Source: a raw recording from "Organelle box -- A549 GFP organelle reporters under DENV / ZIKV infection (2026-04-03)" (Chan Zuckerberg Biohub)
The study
Live A549 human lung adenocarcinoma cells, each well carrying one GFP-tagged organelle marker, were imaged in 3D every 6 h on an Andor Dragonfly spinning-disk confocal. There were four conditions: two uninfected replicate wells, one Dengue-infected well and one Zika-infected well.

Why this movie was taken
It is one of 14 uninfected control fields with this marker (wells A5 and B5); this one is from A5. Left: GFP-tagged GOLGA2, a Golgi apparatus marker, as a maximum projection that may not span the whole cell depth. Right: one plane of label-free phase, reconstructed from brightfield, of the same field. There are only 4 frames, at 0, 6, 12 and 18 h after the first; cells can move, divide or detach unseen between them. Scale 0.352 µm per pixel. Fluorescence is reduced in size and shown at gamma 0.7 with fixed contrast; the brightest parts can saturate. Bleaching, drift and focus are not corrected. No nuclear or membrane channel is shown, and no channel reports infection. Fields of one well may overlap and are not independent replicates. The field was not chosen for any event.

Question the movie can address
In cells given no virus, what do the GOLGA2 signal and the cells look like over 18 h, and what, if anything, changes?

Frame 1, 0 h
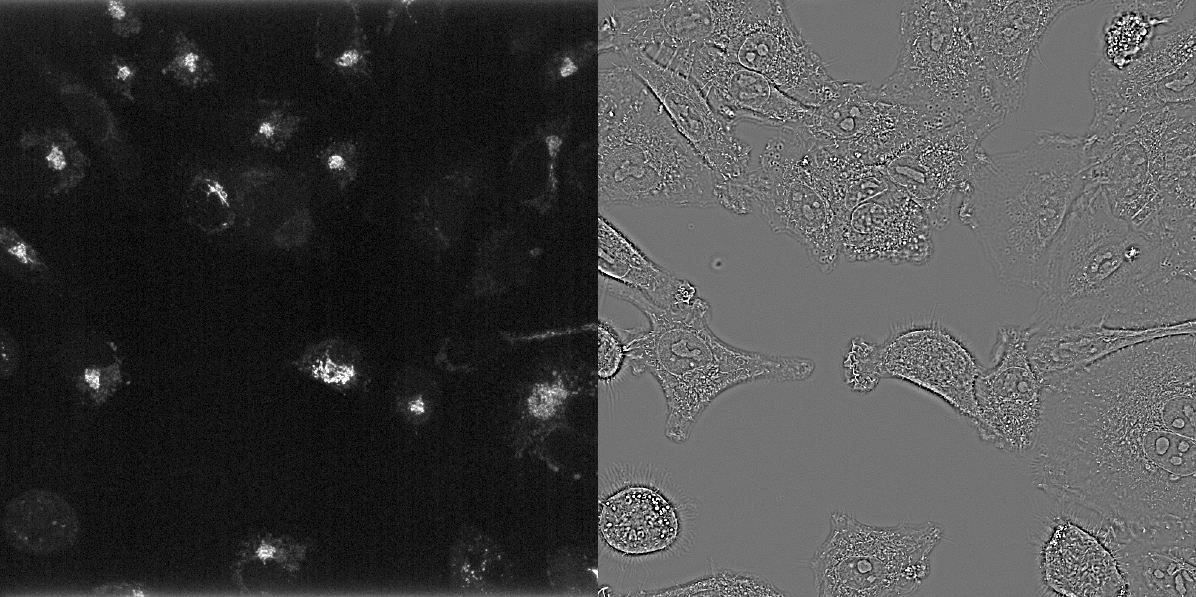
These A549 lung carcinoma cells are reporting their Golgi through GOLGA2 (GM130), a matrix protein on the cis face, where cargo arrives from the ER. In other work, GM130 helps tether incoming vesicles and link stacks into a ribbon, which dynein gathers along microtubules near the centrosome. Mitotic kinases help break that ribbon up, and it is rebuilt after division. Dengue and Zika infection expand the GM130-marked Golgi in other cell lines [PMC8648732], so this virus-free field shows how much Golgi form varies without infection.

Most cells with clear signal are in the interphase arrangement: the star-shaped cell bordering the open gap keeps one compact Golgi beside its nucleus. The form already varies. A cell at the lower edge of the upper cluster carries strands curving around an apparently nuclear space, the domed cell across the gap has a coarse network, and a very broad cell with two apparent nuclei has an extended Golgi whose dense part already lies on the gap-facing side. Several neighbours are nearly dark, probably from uneven tagged-protein expression.

Three cells are rounded or strongly domed. Two of them, one beside the star-shaped cell and one below the broad cell, carry scattered GOLGA2 puncta and no compact Golgi, which fits mitotic dispersal, although no DNA channel confirms it. The third, fringed by thin fibres still attached to the substrate, is packed with large refractile vesicles and has only diffuse signal with faint specks, so stress or vacuolation is as likely as mitosis. The cells are subconfluent, with about a third of the field bare, leaving room to spread, migrate and divide.

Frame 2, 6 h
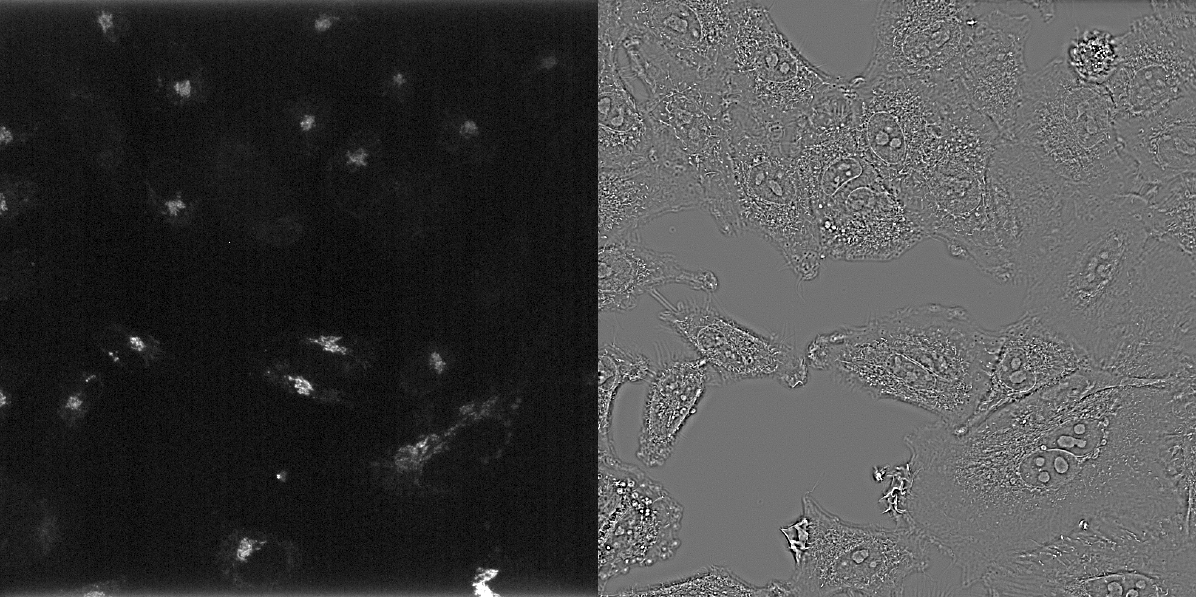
The Golgi is being repositioned and, in some places, probably repartitioned as cells divide and spread. Where one domed cell held a coarse network, two separate GOLGA2 ribbons now lie in a flatter, broader area of cytoplasm. Two apparent nuclei lie side by side there with a thin refractile line between them, and each ribbon sits on the outer side of its own nucleus. This suggests division with a Golgi rebuilt in each daughter, although one ribbon splitting in a binucleate cell is possible because no division was seen. The star-shaped cell has likewise given way to two smaller touching cells, each with a compact Golgi and a few fragments trailing toward the other. These could be daughters, or one could have migrated in.

The broad cell has advanced into the gap, its nuclei moving nearly 40 µm while the refractile clump in the upper cluster shifted about 14 µm. Its Golgi is drawn out into a band beside the two nuclei, densest toward the front. At the lower border a neighbour with far brighter GOLGA2 has also moved inward, showing how unevenly the tagged protein is expressed.

The previously rounded, vesicle-filled cell has flattened but keeps its vesicles and has neither a daughter pair nor a clear compact Golgi, which weakens a mitotic reading. The domed cell with puncta below the broad cell is no longer recognisable, and its fate is unknown.

Many persisting Golgi are dimmer but still compact. The loss is uneven, to roughly 40% in several cells but only about 75% in one near the lower border, so focus or incomplete depth coverage explains it better than uniform bleaching or Golgi dispersal.

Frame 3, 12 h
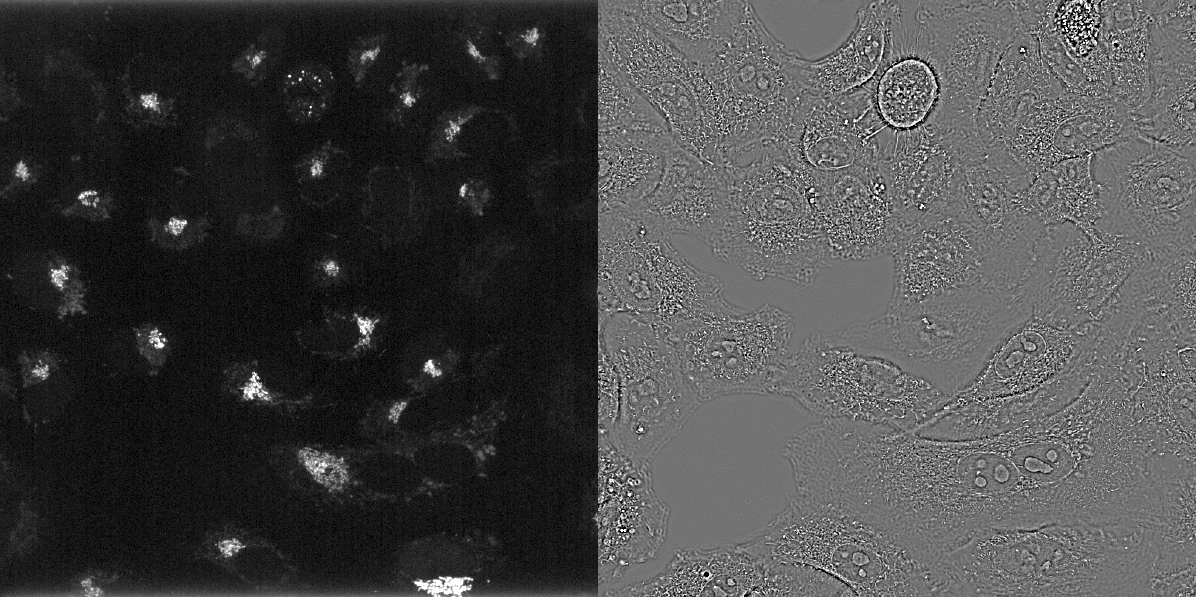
One cell has probably entered mitosis and taken its Golgi apart. In the upper cluster a cell has rounded up, still tied to the substrate by thin fibres, and its GOLGA2 is scattered as bright puncta, grouped mainly to two sides of a clearer middle, while flattened neighbours keep compact Golgi. In other work, mitotic phosphorylation of GM130 accompanies such dispersal, with importin-α blocking the vesicle tether p115 from binding it [PMC6754406]. No chromosomes are resolved here, so the stage is uncertain.

The two ribbons from the domed region now appear to lie in two distinguishable cells, more than 40 µm apart compared with about 18 µm at 6 h, strengthening the reading of two daughters. The broad cell has pushed further into the shrinking gap, with most of its Golgi now a dense mass on the gap-facing side of its nuclei and a fainter remnant of rounded structures behind. The Golgi faced the gap from the start, but the dense part now leads the nuclei by about 34 µm, against about 10 µm at 0 h and 20 µm at 6 h. This fits a forward polarity being strengthened, probably by dynein and the centrosome, which could direct secretion there.

The vesicle-filled cell remains flat with only diffuse signal, so its state is lasting. Compact Golgi are brighter again, so lasting bleaching or loss does not account for the 6 h dimming; focus or depth coverage is likelier.

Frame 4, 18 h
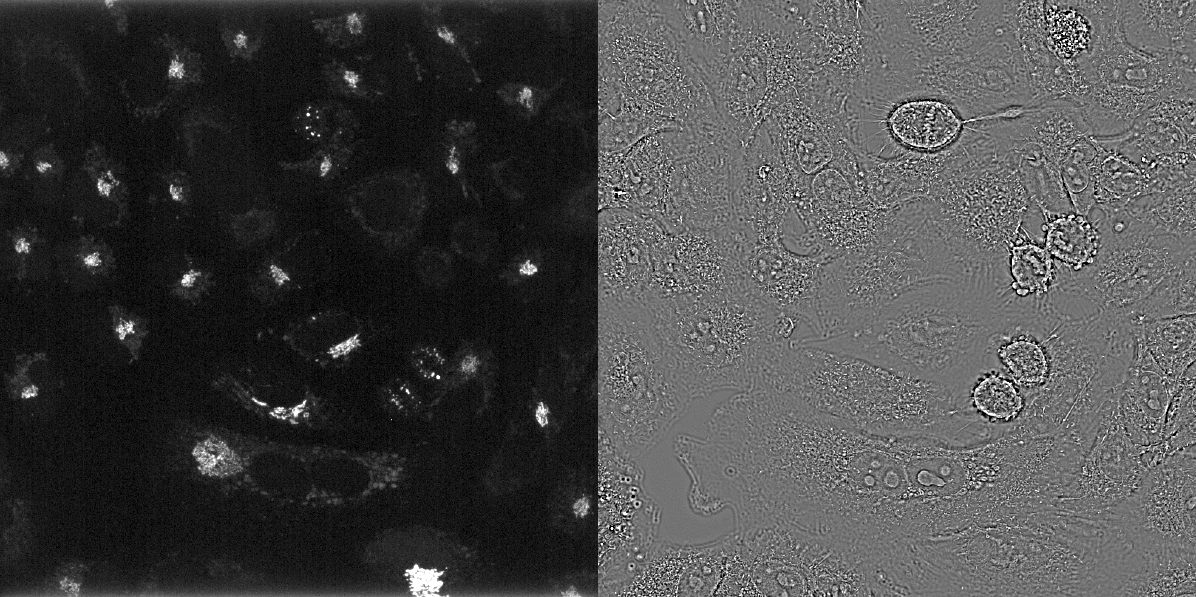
Cell division is now the clearest source of Golgi dispersal in this virus-free field. A rounded, spindle-shaped cell about 25 µm long has a distinct band of dense material across its middle with clearer zones on both sides, as a metaphase plate and spindle would look. Its GOLGA2 is broken into puncta, most of them on one side of the band, so either the Golgi pieces are unevenly placed or the projection misses some of the cell's depth. A rounded cell with puncta stood close by at 12 h. If it is the same cell, rounding over 6 h suggests delayed mitosis or stress; a neighbour entering mitosis would look the same.

Two pairs of small, rounded cells lie in contact, as in late mitosis or shortly after. In the lower pair, both apparent daughters carry scattered GOLGA2 puncta, so the Golgi has been shared out but not yet rebuilt into a ribbon. The upper pair has a blebbing surface, common around cytokinesis but also seen in dying cells, and is nearly dark, probably from low tagged-protein expression.

The broad cell has carried its nuclei nearly 40 µm further into the gap, with its dense Golgi still about 34 µm ahead of them, supporting sustained front-directed polarity. Spreading and migration have nearly closed the gap: bare substrate is down to a few percent of the field at most. The two presumed daughters have reshaped their Golgi into a bar and a curved strand beside the nucleus, while most other labelled cells keep compact Golgi.

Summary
The cells keep their Golgi near the nucleus during interphase, and other work shows that microtubules and dynein gather it there. At 0 h most labelled cells have compact GOLGA2 signal, although strands, a coarse network and an extended form also occur. By 6 h two ribbons lie beside two apparent nuclei where one domed cell held a network. At 12 h they appear to belong to two cells, and at 18 h to have become a bar and a curved strand, probably in daughters.

Rounded or domed cells carry dispersed puncta at 0 h (two cells), 12 h and 18 h. At 18 h one of these has a band like a metaphase plate, and a contacting pair of small rounded cells also carries puncta, fitting the known mitotic disassembly of the Golgi and its inheritance in pieces.

The broad cell, with two apparent nuclei, crosses the gap, its nuclei moving about 90 µm in 18 h. Its densest Golgi already faced the gap at 0 h, and its lead over the nuclei grew from about 10 µm to about 34 µm by 12 h and then held, so strengthened polarity fits better than a complete reorientation. Spreading, migration and probable division nearly close the gap: bare substrate falls from about a third of the field to about 18%, 8% and then a few percent at most.

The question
The movie answers this partly. Without added virus, most labelled cells keep a compact juxtanuclear Golgi in all four frames, while the cell sheet fills in. Dispersed GOLGA2 in rounded cells appears at 0, 12 and 18 h and is probably mitotic, most convincingly at 18 h. Other uninfected fields of this dataset also show rounded cells and pairs with puncta, so scattered signal alone would not indicate infection. Ribbons and extended forms in flat cells, and one lastingly vesicle-filled cell with only diffuse signal, widen the uninfected range further. The dimming at 6 h is uneven, largely reverses by 12 h and is not matched in another field of the same well, so it shows no lasting Golgi loss and probably reflects focus or depth coverage. Six-hour gaps leave division and cell identity inferred, and one field without an infected comparison cannot establish the normal frequency of each form or any viral effect.

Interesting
1. The broad cell keeps its dense Golgi toward the gap while its nuclei advance much farther than the refractile clump in the upper cluster (about 20 µm), which argues against drift alone. One Golgi may serve both nuclei and direct secretion forward. Confidence is moderate for polarity and low for secretion. Label nuclei, centrosomes and secretory cargo, and disrupt dynein or microtubules.

2. A rounded cell with GOLGA2 puncta appears in nearly the same place at 12 and 18 h, with a plate-like band at 18 h and puncta mostly on one side of it. It could be one cell delayed in mitosis, or successive divisions of neighbours. Confidence in metaphase at 18 h is fairly high, and in a delay low. Image every 5 to 10 min through the full cell depth with a DNA label and a mitotic marker.

3. At 12 and 18 h the broad cell has many faint, rounded GOLGA2-channel structures around its nuclei, beyond the dense Golgi, with hints of them earlier. They lie where phase shows clustered refractile granules, so they could be signal on or around lysosomes or vacuoles, autofluorescent granules, swollen Golgi fragments or mislocalised tagged protein. Confidence is moderate that they are present and low about their identity. Image untagged cells, and stain endogenous GM130 with trans-Golgi and lysosomal markers.

